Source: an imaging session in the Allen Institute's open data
# Inhibitory cells of the higher visual areas surge when the mouse is at its quietest

When this mouse ran, parvalbumin (PV) interneurons brightened in all four visual areas recorded. That was expected. But when it had sat still for a minute or so and its pupil had shrunk, many of the same cells brightened again, together, for about five seconds at a time. These surges were strong in two higher visual areas, weaker in a third, and largely spared the cells sampled in the primary visual cortex. Where surges were strong, PV cells were busy at both ends of the arousal range and quieter in between. The experiment was designed to study visual motion, yet the animal's state moved these cells more than the moving stimulus did.

## The cells and the experiment

PV cells are fast-spiking neurons that inhibit their neighbours at the cell body. Other work shows that they collect input from many nearby pyramidal cells and are broadly tuned, although each is wired most strongly to pyramidal cells whose responses resemble its own (Znamenskiy et al., 2024, Neuron). A PV cell thus reports on a local excitatory group and also restrains it.

The recording comes from one five-month-old male mouse in the Allen Institute's OpenScope programme, with the calcium indicator GCaMP6s in its PV cells. Four areas were imaged together for 63 minutes, each at two depths between 167 and 263 µm, roughly layer 2/3. There were 83 clearly visible cells: 10 in the primary visual cortex (V1), 18 in the lateromedial area (LM), 22 in the anterolateral area (AL) and 33 in the rostrolateral area (RL). AL and RL are usually assigned to the dorsal stream, which links vision to movement. Activity is given as the change in fluorescence, in percent of a cell's baseline.

The mouse was head-fixed on a wheel and had no task. It saw 1,989 one-second displays of bright moving dots, half a second apart. The dots filled the screen, a round patch a little above its centre, or both with conflicting directions. The patch was usually about 20° wide, and ranged from 15 to 45°. The dots varied in density, speed and coherence, which is the share of dots moving the same way. Twelve minutes of sparse flashed squares followed. A trace of screen light reached the microscope within about 25 ms of each logged onset, which confirms the timing.

## Surges at rest

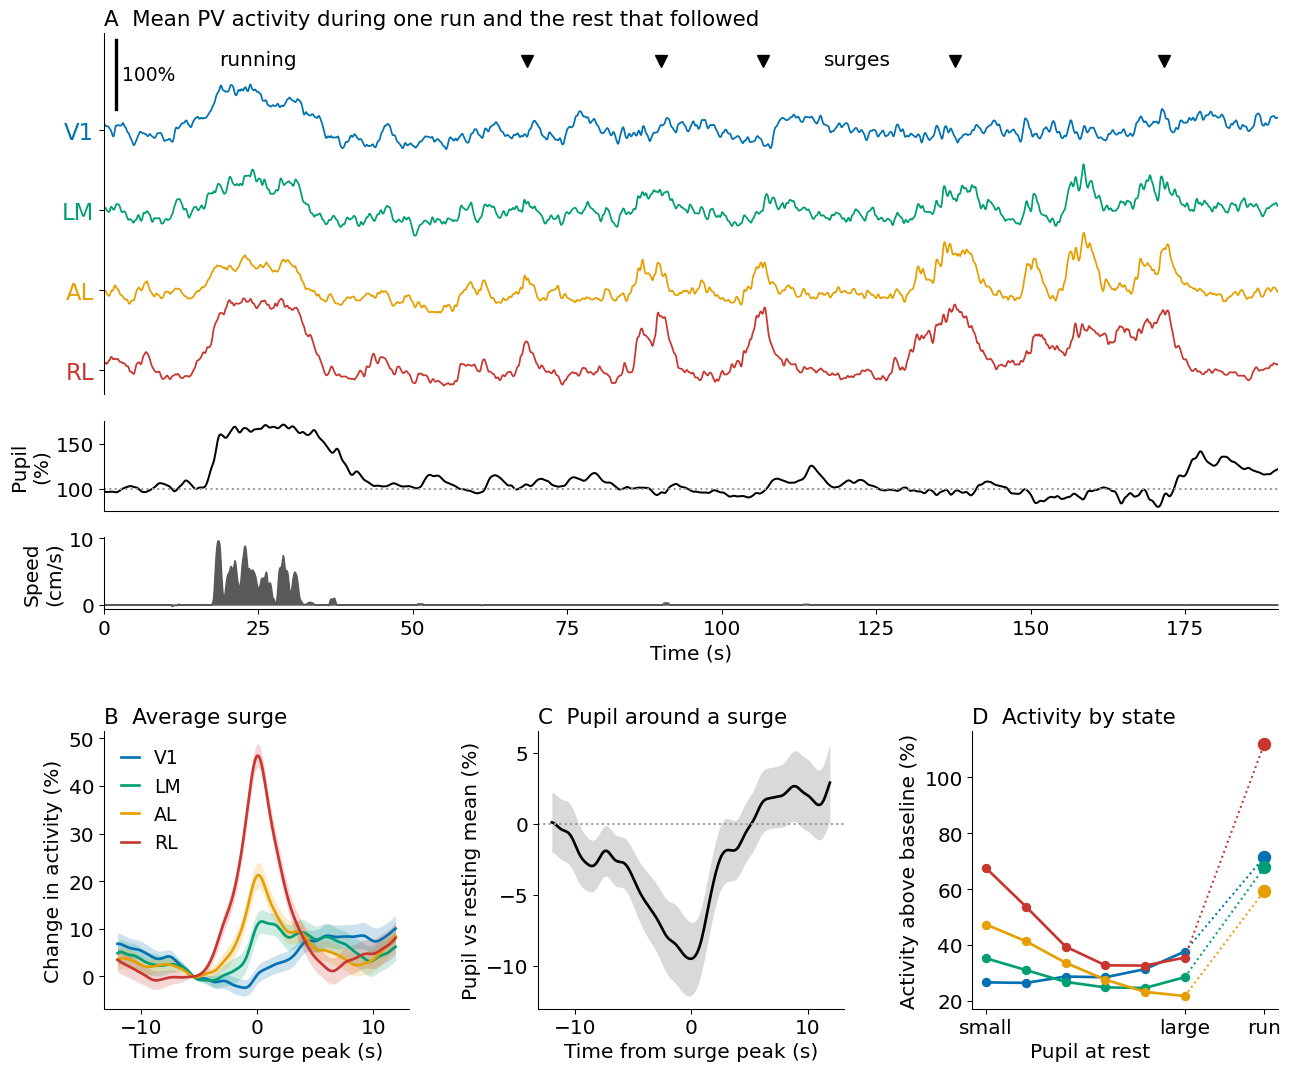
*A: area averages during the flashed squares. B and C: averages over 77 surges picked out in RL, with standard errors. D: activity during the flashed squares, from the smallest to the largest resting pupils and then running.*

The mouse rested for 40 of the 63 minutes. In that time the RL population surged 77 times, for a median of 4.6 seconds at half height. At the peak, RL cells had risen by 46% on average, AL cells by 21% and LM cells by 10%. The V1 average rose only afterwards, as the pupil reopened. Most RL and AL cells took part, but only a third of the LM cells and a single V1 cell. The order among the higher areas depends on where the events are picked out. Events found in AL raised RL and LM by 25% each and V1 by 11%. Either way, V1 took the smallest part.

Surges belonged to deep rest. They came 0.6 times a minute between 8 and 20 seconds after a run, and 2.4 times a minute once 40 seconds had passed. The pupil narrowed as a surge built up, reached about 10% below its usual resting diameter at the peak, and recovered within five seconds. Three quarters of the surges peaked while the pupil was in the smallest third of its resting range. AL's own peaks did the same (64%), whereas V1's peaks avoided that state (12%).

The result is a U-shaped relation to arousal. During the flashed squares, RL cells stood 68% above baseline when the pupil was smallest, 33% at middling sizes and 112% during running. V1 cells simply climbed, from 27% at the smallest pupils to 38% at the largest and 72% during running. RL and AL also rose at the smallest pupils during the dots, whereas LM did so only during the squares.

Surges occurred with both kinds of stimulus, and twice in the short blank pauses. The eyelid was as steady as in ordinary rest. The pattern across cells remained when the glow of the surrounding tissue was fully subtracted. Nor did surges look like a shift of focus, since cells that were drifting into focus and cells that were drifting out both brightened.

The texture of a surge hints at its cause. In AL and RL, fluctuations at 1 to 2.5 Hz had three to four times the power they had in ordinary rest, and at least twice the power they had during running. Head-fixed mice often fall asleep, and can do so with open eyes (Turner et al., 2020, eLife). PV activity also builds up during slow-wave sleep (Niethard et al., 2021, Journal of Neuroscience). My guess is that the surges are brief drowsy spells, in which synchronous volleys of excitation recruit PV cells in the higher areas while V1 stays tied to the screen. No electrical recording was made, so sleep is unproven, and some other synchronous rhythm, normal or abnormal, could be responsible.

## Cells in one area follow the pupil in opposite directions

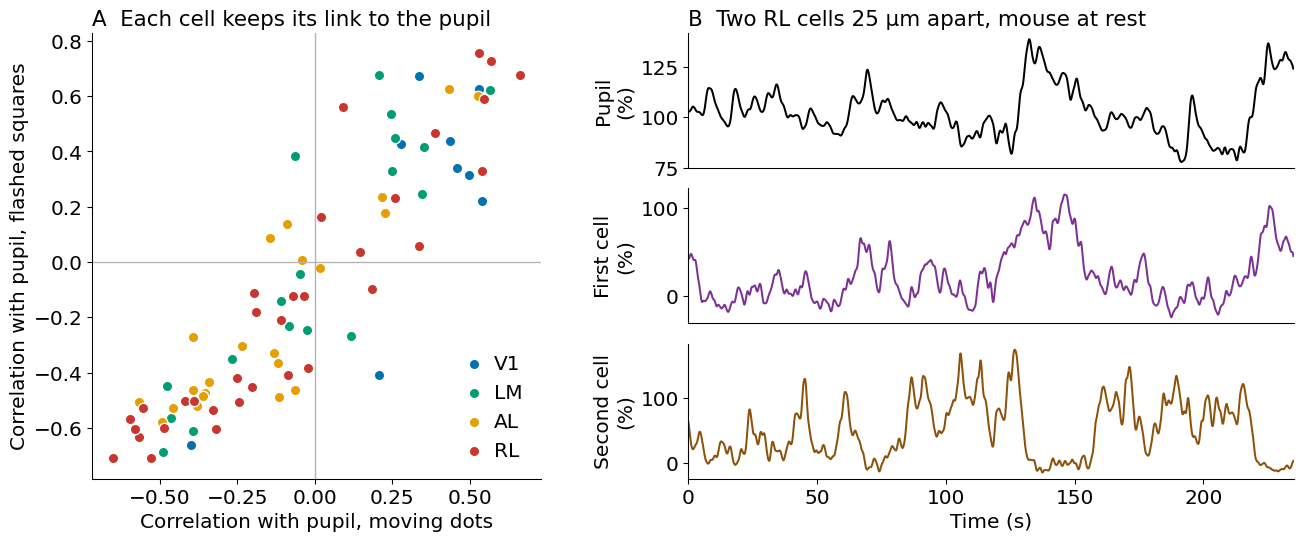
*A: each point is one cell's correlation with resting pupil size under the two stimuli. B: the neighbouring pair with the most sharply opposed habits.*

At rest, 33 cells were reliably more active when the pupil was small, and 25 when it was large, after allowing for the pupil's reflex to light. Of the 33 small-pupil cells, 32 joined the surges. Only 2 of the 25 large-pupil cells did. That overlap is partly built in, since surges come when the pupil is small. Between surges, the typical small-pupil cell kept its habit in weaker form, with a correlation of about −0.2 instead of −0.4.

This was a stable trait. A cell's link to the pupil during the dots predicted its link during the flashed squares with a correlation of 0.90 across cells, and only two cells reliably changed sign. The areas differed in their mixture. Large-pupil cells outnumbered small-pupil cells by 8 to 1 in V1 and by 7 to 5 in LM. They were the minority in AL (3 to 11) and RL (7 to 16). Small-pupil cells tended to be commoner at the shallower depth, but that trend was borderline.

The two kinds could sit side by side. Two RL cells just 25 µm apart correlated with the pupil at +0.59 and −0.71, and the contrast was already present in their raw fluorescence. Meanwhile, one strongly surging RL cell tracked a cell in AL and a cell in LM with correlations of about 0.85. These were the extremes. About nine in ten pairs within 50 µm were positively correlated, and resting cells were on average more alike within an area (0.20) than between areas (0.09). Still, a PV cell could have more in common with a partner in another area than with the cell next to it.

Cells that merely averaged all the activity around them could not behave like this. The two kinds may draw on different excitatory groups, or they may respond differently to arousal signals such as acetylcholine and noradrenaline. They could be distinct PV subtypes or the two ends of a continuum. This session cannot decide.

## Running recruits both kinds

The mouse ran for only 11% of the session, slowly, at a median of 4 cm/s. That was enough to raise activity in 63 of the 83 cells and lower it in 7, five of them in RL. The average rise was 61% in V1, 53% in LM, 32% in AL and 70% in RL. One RL cell rose by about 370%. Wheel movement predicted 17 to 36% of the average cell's variance, depending on area, in stretches of time set aside for testing. The dots predicted 0 to 16%.

Running was more than a continuation of pupil dilation. It excited 23 of the 25 large-pupil cells, but it also excited 18 of the 33 small-pupil cells and suppressed only 6. Many cells were therefore driven both during locomotion and during deep rest, perhaps by separate inputs.

In V1, running added activity without clearly amplifying vision: the response to dots was 21% during both running and ordinary rest. PV cells in V1 are known to respond to locomotion even in darkness (Pakan et al., 2016, eLife), so a non-visual input is the likely source here too.

## V1 cells respond to more dots, AL cells to faster dots

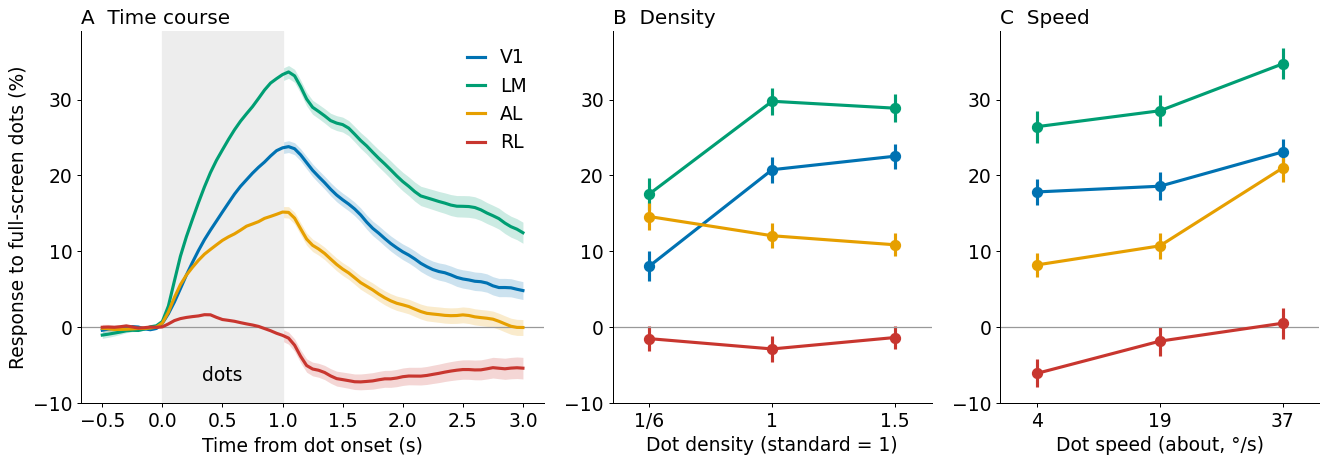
*Responses to full-screen dots, measured against trials that showed only a small patch. Bands and bars are standard errors.*

Full-screen dots excited all 10 V1 cells, 14 of 18 LM cells and 16 of 22 AL cells. Late in the display, the area averages were 21%, 30% and 14%. These values are relative to trials with only a small patch, 15 to 20° wide, because there were no blank trials. That patch seems to have missed most receptive fields. Placing it inside the full-screen display, moving the opposite way, changed the response of only three cells.

The areas weighed the dots differently. A sixfold increase in density raised the V1 response from 8% to 21% and the LM response from 18% to 30%. The AL response did not grow (15% and 12%), and in about a third of AL cells it shrank. Faster dots raised the average in every area, but most in AL. From about 4 to 37° per second, the AL response rose from 8% to 21%, LM from 27% to 35%, and V1 only from 18% to 23%. If PV cells reflect their excitatory neighbours, this V1 circuit scaled with the amount of texture and light on the screen. The AL circuit needed only a few dots and cared more about how fast they moved.

RL stood apart. Ten of its cells were excited, ten were suppressed, and the average was zero. After the dots ended, 22 of the 33 were less active than after a small patch, by up to 7% on average across the area. Much of that gap came from activity creeping upward when the screen stayed nearly dark. The weak excitation need not be typical of RL, since this field may have looked toward a part of space that the screen covered poorly.

Surges may also weaken vision. When dots arrived during a surge, the LM response fell from 31% to 25% and the AL response from 15% to 9%. The RL response turned from +2% to −6%. V1 lost about five points as well, although the size of all these drops depended heavily on how a surge was defined. A bright display may cut a surge short. Since V1 hardly surged, visual drive may also simply be weaker when arousal is low.

## Coherent motion adds little, except in a few cells

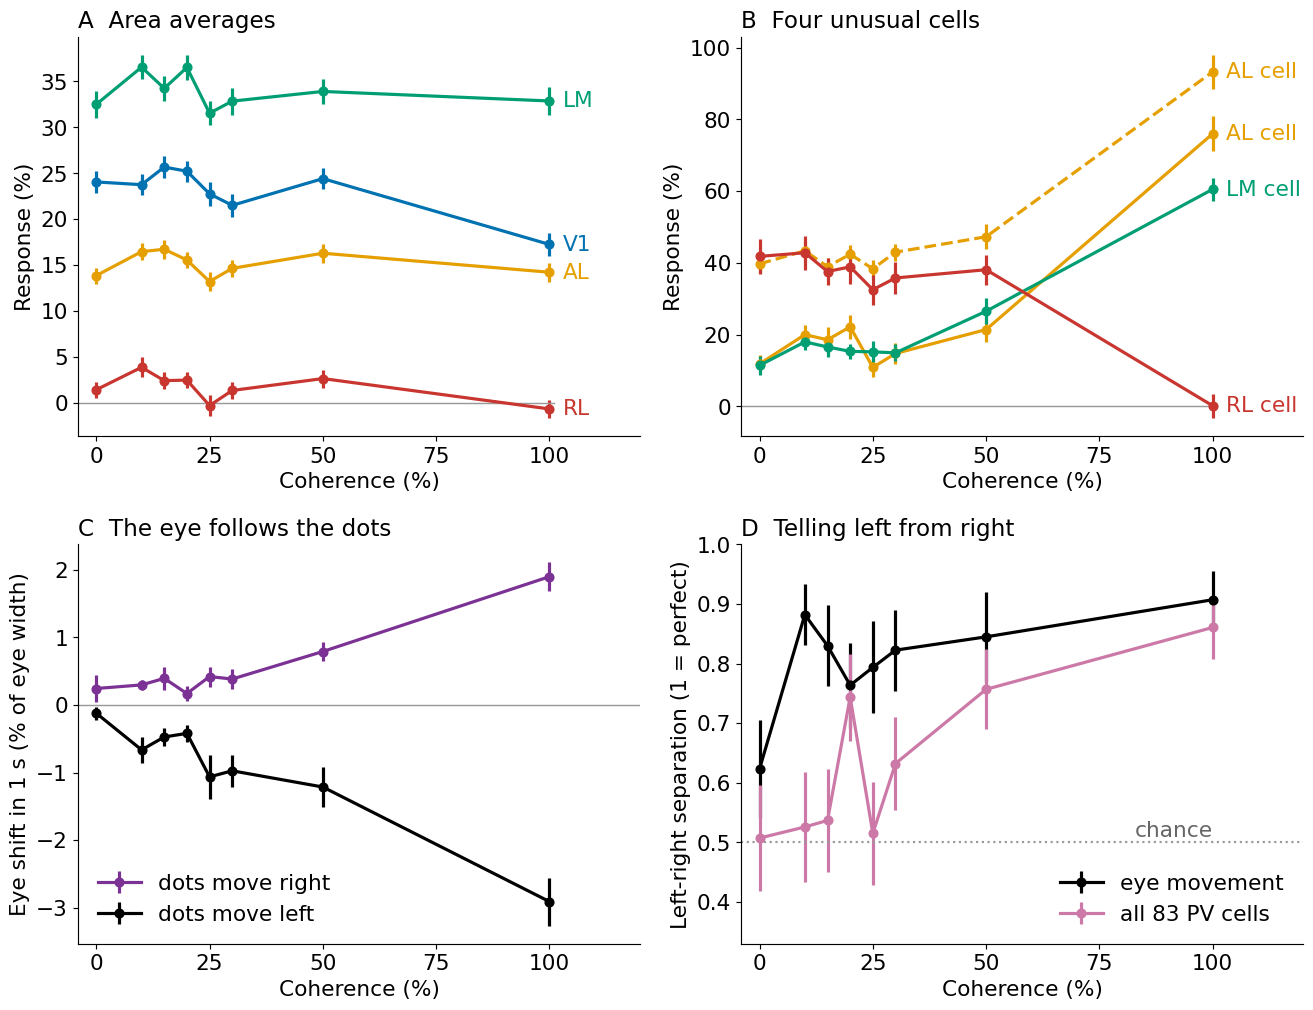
*A and B: responses as more of the dots move together. C: the eye's median horizontal drift. D: how well single trials separate leftward from rightward motion.*

Earlier imaging of excitatory cells found that activity in mouse visual cortex grows with coherence, especially in dorsal areas such as AL and in cortex serving the lower visual field (Sit and Goard, 2020, Nature Communications). The PV populations here showed no such growth. From fully random to fully coherent motion, the LM response stayed at 33% and the AL response at 14%. The V1 response fell from 24% to 17%.

Single cells were more varied. Coherence weakened the response in 31 cells and strengthened it in 7, and the pattern repeated between the two halves of these trials (correlation 0.84). Allowing for eye and wheel movement changed the counts little. The excess of weakened cells is less secure, however. The patch-only trials showed a noisy trend in the same direction. Discounting it left nine cells of each kind and made the V1 decline unreliable.

Four cells were striking. Two in AL rose from 12% to 76% and from 40% to 93% between random and coherent motion, and one in LM rose from 11% to 61%. All three gained for every direction tested. One RL cell did the reverse. It responded by 42% to random motion, by 38% at half coherence, and not at all when every dot moved together at the same standard speed. It was also strongly active in surges and suppressed by running. In all four, most of the change came between 50% and 100% coherence, where no intermediate level was shown.

Pooling may account for part of this. Random dots stimulate pyramidal cells of every preferred direction, whereas coherent dots stimulate only some, so a cell that sums them all need gain nothing from coherence. Direction preferences were indeed weak: in a typical well-driven cell, the better of left and right gave only 10 to 20% more response. But pooled excitatory activity did grow with coherence in the earlier study, so the part of space these fields served may matter too. Cells weakened by coherence also tended to prefer fast dots, and may favour the rapid local change in a random display. The three coherence-loving cells may instead listen to pyramidal cells that are themselves suppressed by conflicting motion. These are guesses.

## The eye detects weak motion better than these cells do

The mouse's eye drifted with the dots, as in the optokinetic reflex that steadies the retinal image. It did so even when only one dot in ten carried the signal. At 10 to 20% coherence, in trials without blinks, the eye's drift ranked a leftward and a rightward trial correctly 83% of the time, where chance is 50%. All 83 PV cells together managed 61 to 64%, about what the eye scored by luck with fully random dots. With fully coherent dots the two were close, at 91% and 86%, though some of the cells' signal could stem from the eye movement itself.

The eye followed leftward motion, presumably toward the nose, about one and a half times as far as rightward motion. It also gave great weight to the region around the patch. A 45° patch moving against the rest of the screen almost cancelled the drift, while a 30° patch barely affected it.

The reflex depends on brainstem nuclei that receive direct retinal input and favour motion toward the nose, while visual cortex adjusts its strength (Liu et al., 2023, Nature Communications). It therefore has its own route to the motion signal, and can draw on far more of the screen than four small fields of cortex see. Weak motion clearly got into this animal's brain, but left at most a faint mark on the sampled PV cells. Pyramidal cells, which were not recorded, may have carried much more.

## The previous display leaves at most a brief mark

After a full-screen display, the first 0.3 seconds of the next response in V1 and LM were about a sixth to a fifth smaller than after a small patch. In V1 the early response fell from 7.9% to 6.4%, and in LM from 13.3% to 11.1%. AL and RL showed no reliable loss. The effect was borderline when only motionless trials were counted, and it had gone by the end of the display. Repeating the same direction of motion weakened the response in no area. In AL it added about three percentage points.

Mild adaptation of the incoming visual signal would explain the early loss, and so would the narrower pupil left by a bright display. Even a cell that pools all directions should inherit direction-specific fatigue from its inputs. Its absence suggests that one second of dots does little to tire the direction-selective inputs, or that they supply little of the drive.

## How far this goes

This is one mouse, with one small field in each area and only ten cells in V1. Receptive fields could not be mapped, so differences between areas could partly be differences in the part of visual space each field served. The focus also drifted, and a third of the cells changed in brightness by more than a factor of 1.5 over the hour. The ordering of the areas' dot responses and the cells' links to the pupil held up despite this. Calcium follows the firing of PV cells slowly and says nothing direct about the inhibition their targets received.

Within those limits, the session shows that a still mouse is not in a single state. As it settled, one set of PV cells quietened and another, concentrated in RL and AL, began to surge together. An average over all stationary periods would hide both.

